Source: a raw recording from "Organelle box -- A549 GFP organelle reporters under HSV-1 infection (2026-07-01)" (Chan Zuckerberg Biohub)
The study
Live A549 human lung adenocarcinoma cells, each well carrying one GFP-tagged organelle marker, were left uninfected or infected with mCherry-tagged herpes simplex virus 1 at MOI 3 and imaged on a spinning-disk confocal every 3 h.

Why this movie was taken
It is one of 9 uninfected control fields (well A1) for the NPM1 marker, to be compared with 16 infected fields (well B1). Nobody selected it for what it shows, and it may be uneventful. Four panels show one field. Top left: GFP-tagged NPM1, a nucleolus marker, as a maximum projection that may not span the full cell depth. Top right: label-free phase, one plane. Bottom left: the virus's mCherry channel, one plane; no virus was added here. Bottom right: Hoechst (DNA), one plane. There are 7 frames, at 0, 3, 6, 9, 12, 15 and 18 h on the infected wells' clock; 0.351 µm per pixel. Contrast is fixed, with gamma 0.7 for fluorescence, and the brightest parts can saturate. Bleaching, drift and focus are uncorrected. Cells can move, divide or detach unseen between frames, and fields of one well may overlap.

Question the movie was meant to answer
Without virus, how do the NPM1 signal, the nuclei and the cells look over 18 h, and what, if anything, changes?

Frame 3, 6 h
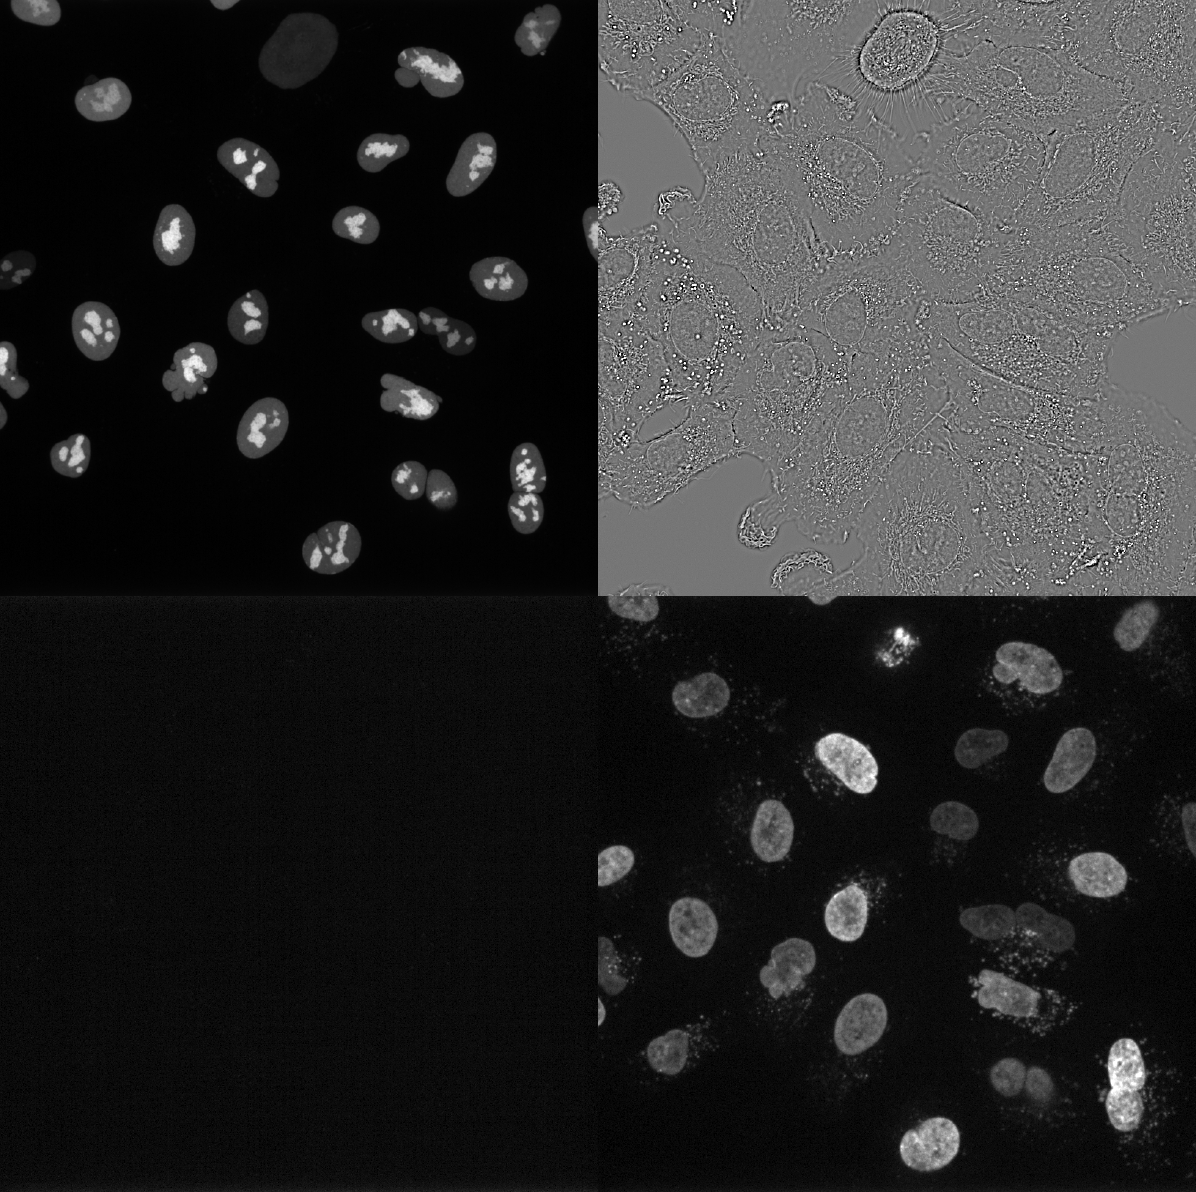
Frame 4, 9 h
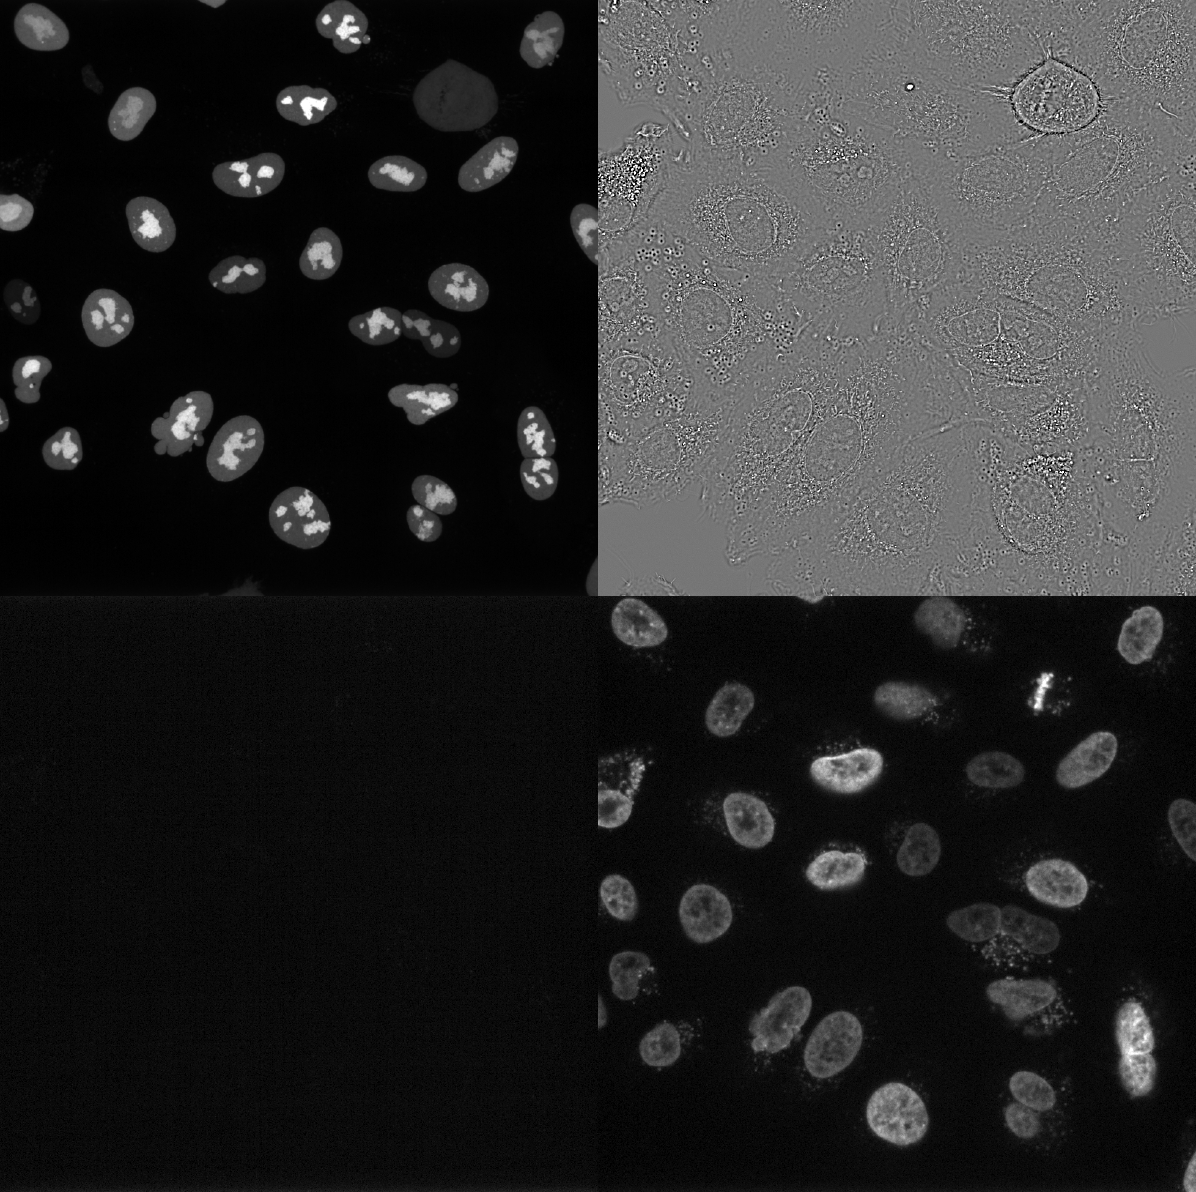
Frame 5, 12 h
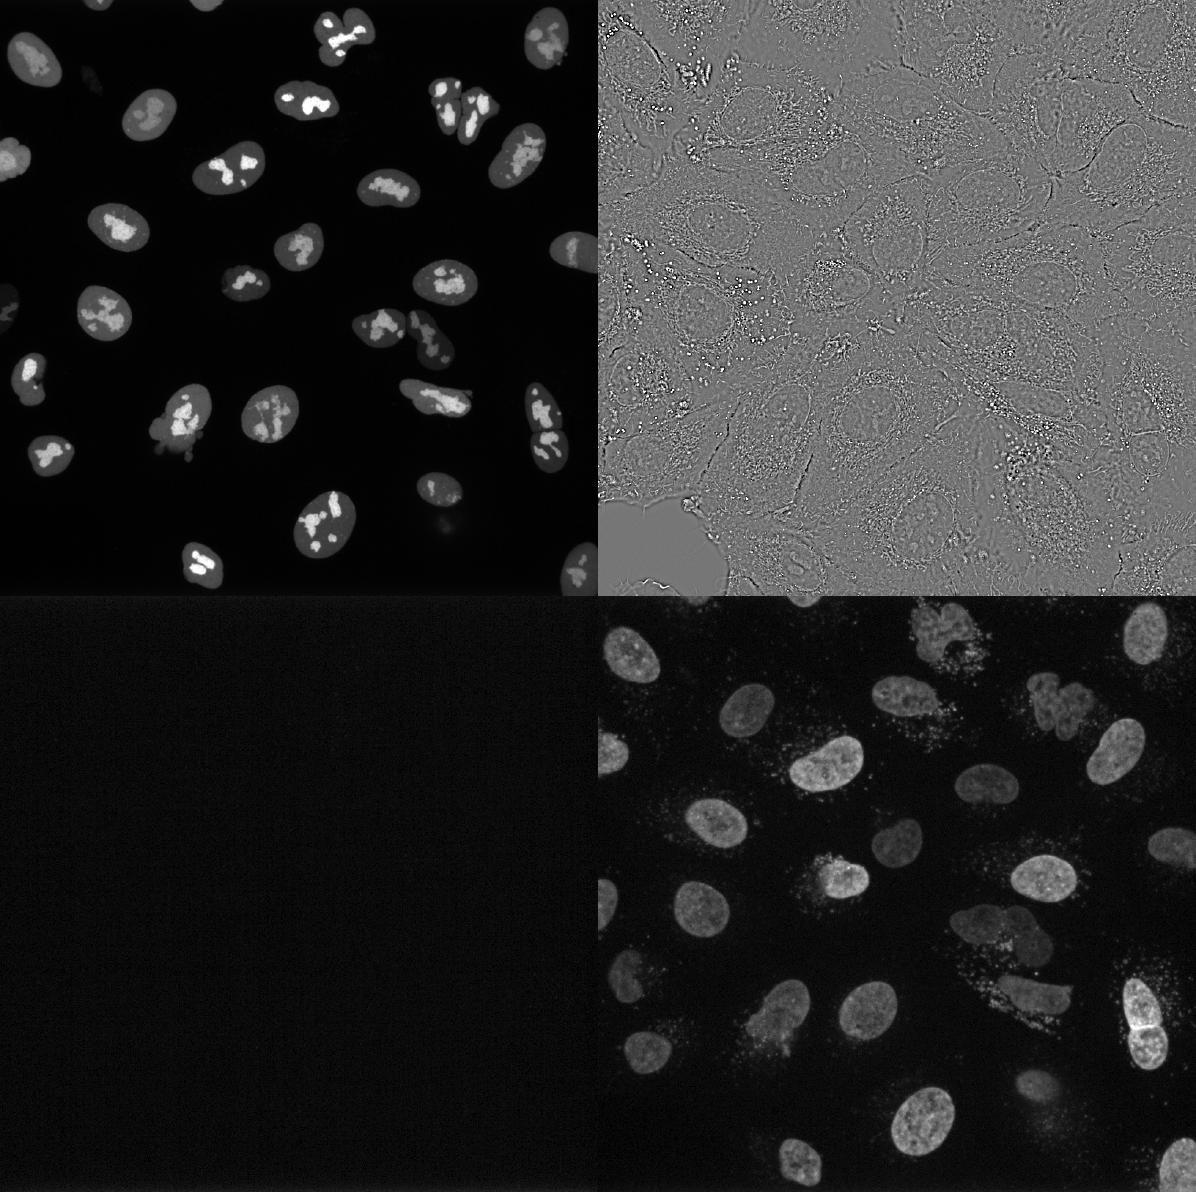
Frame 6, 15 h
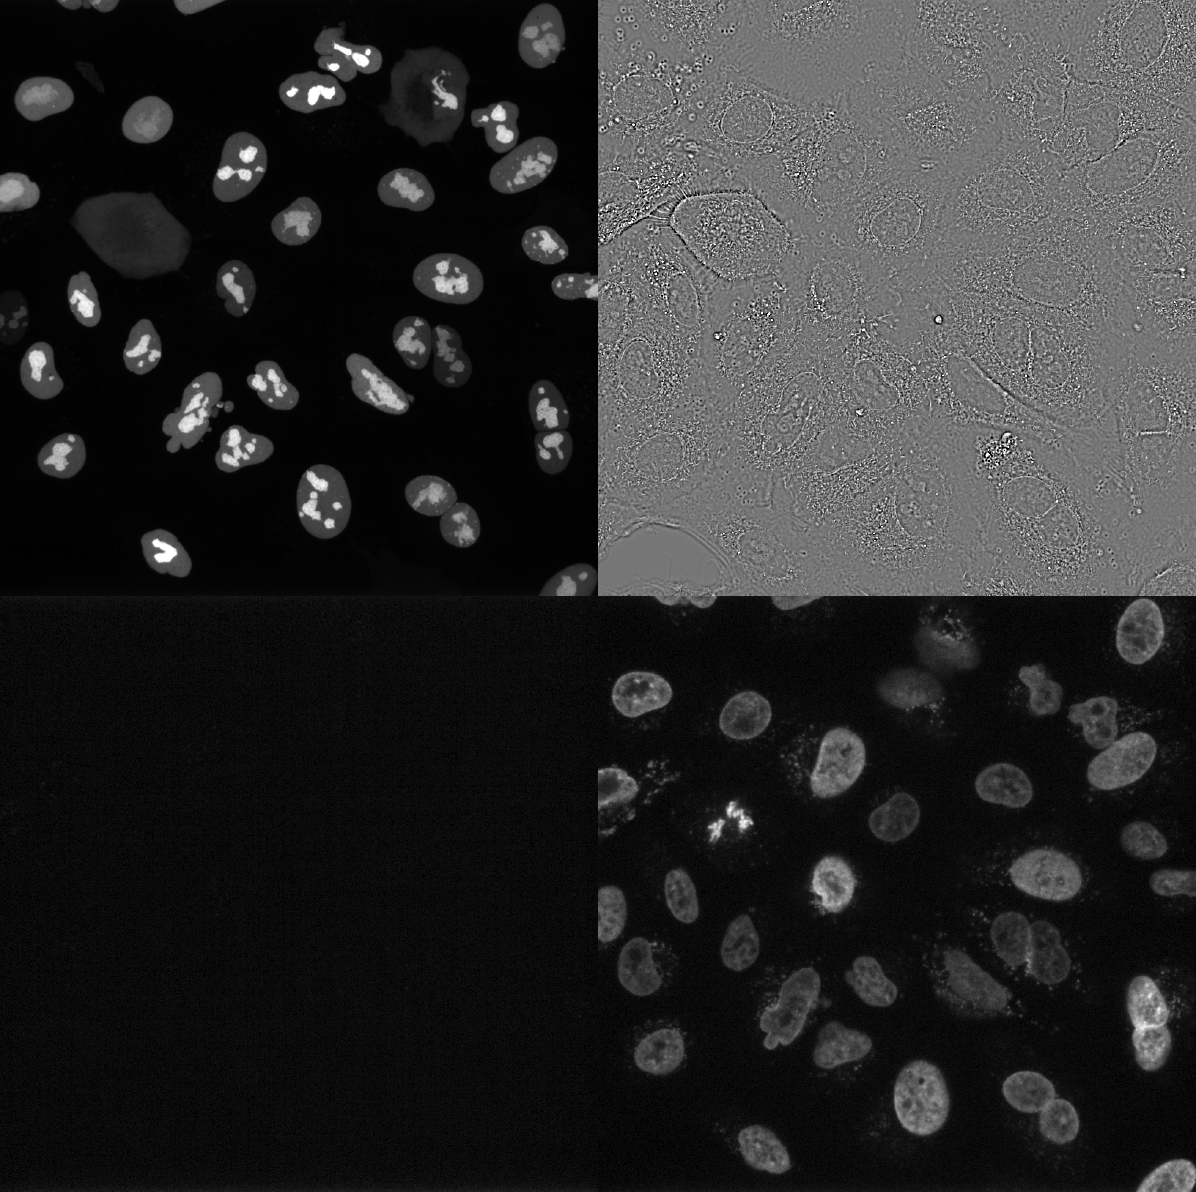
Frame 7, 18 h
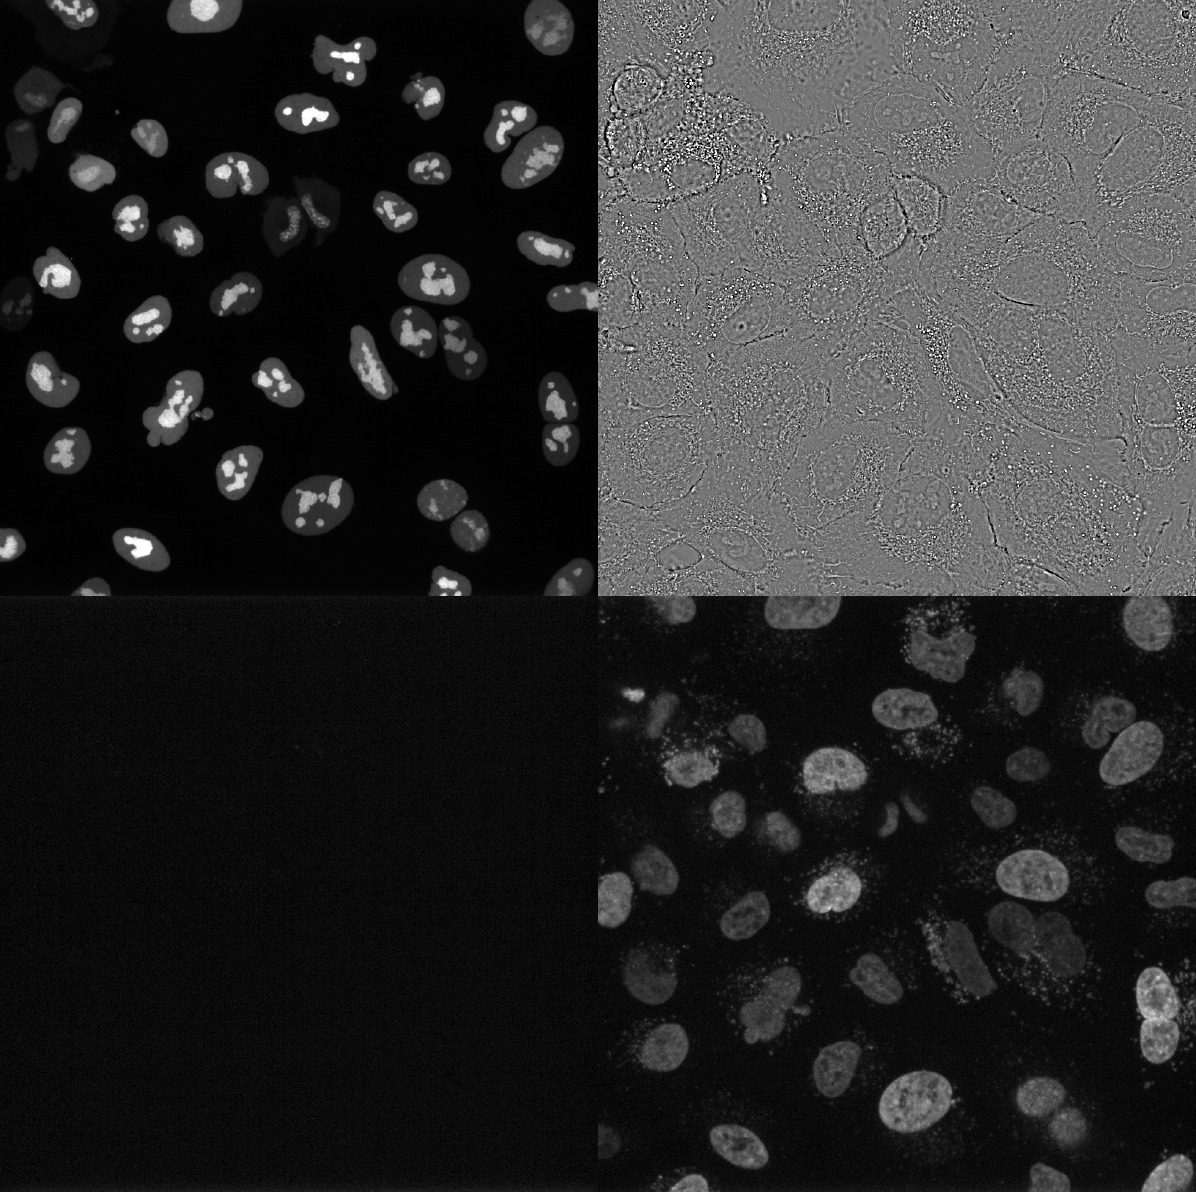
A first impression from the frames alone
Interphase daughter nucleus releases NPM1 into its cytoplasm while keeping nucleolar strands, then recovers within 3 h without virus. Seen: at 12 h this lobed nucleus has elongated nucleoli and a cleared cytoplasm. At 15 h NPM1 fills the cell, bright strands remain, and Hoechst is uncondensed. At 18 h the cytoplasm is clear and compact nucleoli are back. Established: lobed nuclei are prone to envelope rupture, and ESCRT-III can reseal it. Inference: the mobile NPM1 pool escaped while the rDNA-bound or condensed pool was retained, so the event would read out the two NPM1 pools separately. It can also mimic viral dispersal in an uninfected well. A transient import defect or stress release is an alternative.

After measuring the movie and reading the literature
A lobed nucleus briefly leaks its NPM1
In uninfected lung cancer cells, an oddly lobed nucleus that had recently divided spilled the nucleolar protein NPM1 into the whole cell while part stayed in the nucleolus, and within 3 hours the cytoplasm was clear again, most likely because the nuclear envelope tore and resealed.

The decisive test, an NLS reporter with an envelope marker at minute intervals, cannot be run on these data. What is seen is NPM1 leaving a nucleus and returning; a tear that reseals is inferred.

A cell in the upper right of this uninfected field divides at about 9 h and leaves two lobed daughters at 12 h, both with bright nucleoli and an empty cytoplasm. At 15 h one daughter's cytoplasm glows with NPM1 while its sister, alongside, is unchanged. At 18 h the glow is gone. Nucleoplasmic NPM1 goes from 0.135 to 0.072 and back to 0.134; cytoplasm goes from 0.001 to about 0.05 to zero. Hoechst is uncondensed. Of 5 objects with cytoplasmic NPM1 in this movie's screen, this is the only one without bright, condensed DNA.

The full sequence is seen in 2 nuclei in 2 of 4 uninfected fields. In A_1_2 a lobed nucleus is clear at 9 and 12 h, leaks at 15 h and is clear at 18 h. A third nucleus leaks at 6 h and may simply be early after division. Others show only a fading tail.

The best explanation is a brief rupture, which is well documented with NLS reporters. A short import defect remains possible. That lobed shape causes it is not shown: about 3 of 117 non-mitotic low-solidity objects leak, and one paper separates lobulation from rupture-prone blebs.

The claim that a bound nucleolar pool stays behind is only partly right. Nucleolar NPM1 falls to 0.61 of its 12 h value here and to 0.46 in A_1_2. Four of 179 ordinary frame-to-frame links fall as far as the first and one as far as the second, so this cell's loss is unusual but not unique. A_1_2 rebounds (270 to 502); this cell barely does (165 to 182) and keeps a dim lobe, buds and puncta. An exchanging nucleolus is therefore a hypothesis.

Could the data format produce this? A maximum projection cannot make NPM1 leave and re-enter one nucleus beside a stable sister, but it can distort amounts, as can saturation in A_1_2 and thresholds. The 3 h sampling hides onset and duration.

The nearest paper opened, PMC4962089, has the same event class without a nucleolar readout in the passages seen. What remains new is NPM1 followed through such an event in two nuclei. Practically, cytoplasmic NPM1 in an infected field is not by itself a viral effect.

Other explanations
1. Transient import/export defect or stress release with intact envelope: about 12%. Untested without an NLS reporter. One-daughter restriction and near-equalisation favour rupture.
2. Delayed post-mitotic import (early G1): about 4%. Early-G1-like cells do show cytoplasmic NPM1 (A_1_2 at 9 h, A_1_6 at 12 h), but this pair was already clear at 12 h. It may explain A_1_2 L at 6 h.
3. Second mitosis or prophase: under 2%. Hoechst is uncondensed and one nucleus is present at 18 h; only one Hoechst plane.
4. Overlapping cell or projection artefact: about 2%. Nucleoplasm falls as cytoplasm fills, then both reverse.
5. Virus: no virus added, mCherry flat.

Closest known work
NEAREST, PMC4962089 (opened passages): spontaneous ruptures in lamin A/C-deficient mouse fibroblasts; NLS reporter leaks and recovers, mean half-time 54 +/- 44 min, H2B stays, rupture-prone nuclei more deformed. Same event class and compatible time scale; differs in cell type, marker and no nucleolar readout in passages seen. What is left as new: following nucleolar NPM1 through such an event in uninfected A549.
PMC8657813 (opened passages): transient interphase rupture in HT1080, NLS recovery, ESCRT/BROX repair; segregation errors raise frequency. Not NPM1.
PMC13761373 (opened passages): blebs usually form within 12 h after mitosis and lead to rupture in mouse fibroblasts; it says lobulations, unlike blebs, are not associated with rupture.
PMC8928808 (opened passages): in A549, lamin-B is diluted at high nuclear curvature, linked to rupture; no NPM1 seen.
PMC4786410 (not opened, search abstract): NPM1 in the phase-separated nucleolus.
PMC3342953 was requested from memory and was unavailable.

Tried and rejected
The first automatic search also caught mitotic, early-G1, dying and dim overlapping cells, so it only found candidates. The second recovered this event and A_1_2 U (fused with its neighbour) but missed A_1_2 L, so it gives no rate. Whole-cell NPM1 totals were not used: a mitotic cell (292) and its two daughters (882) disagree in this projection. A_1_2 nucleolar values from a box and unsplit masks mixed two nuclei and were replaced by split nuclei; the split failed at 3 h. An A_1_2 U cytoplasm ring at 15 h (0.008) was diluted by other areas; the outer-cytoplasm value is 0.059. Subtracting the threshold makes this cell's fall look larger (143 to 72, then 94), so the plain sums are quoted. The links in a check were not checked by eye and may include mis-tracks. Non-leaking neighbours also drift down (240 to 188 from 9 to 18 h; another 181 to 105 from 15 to 18 h), so nucleolar loss alone is not diagnostic. Strands as a rupture-specific shape were not accepted: A_1_2 U fragments instead.

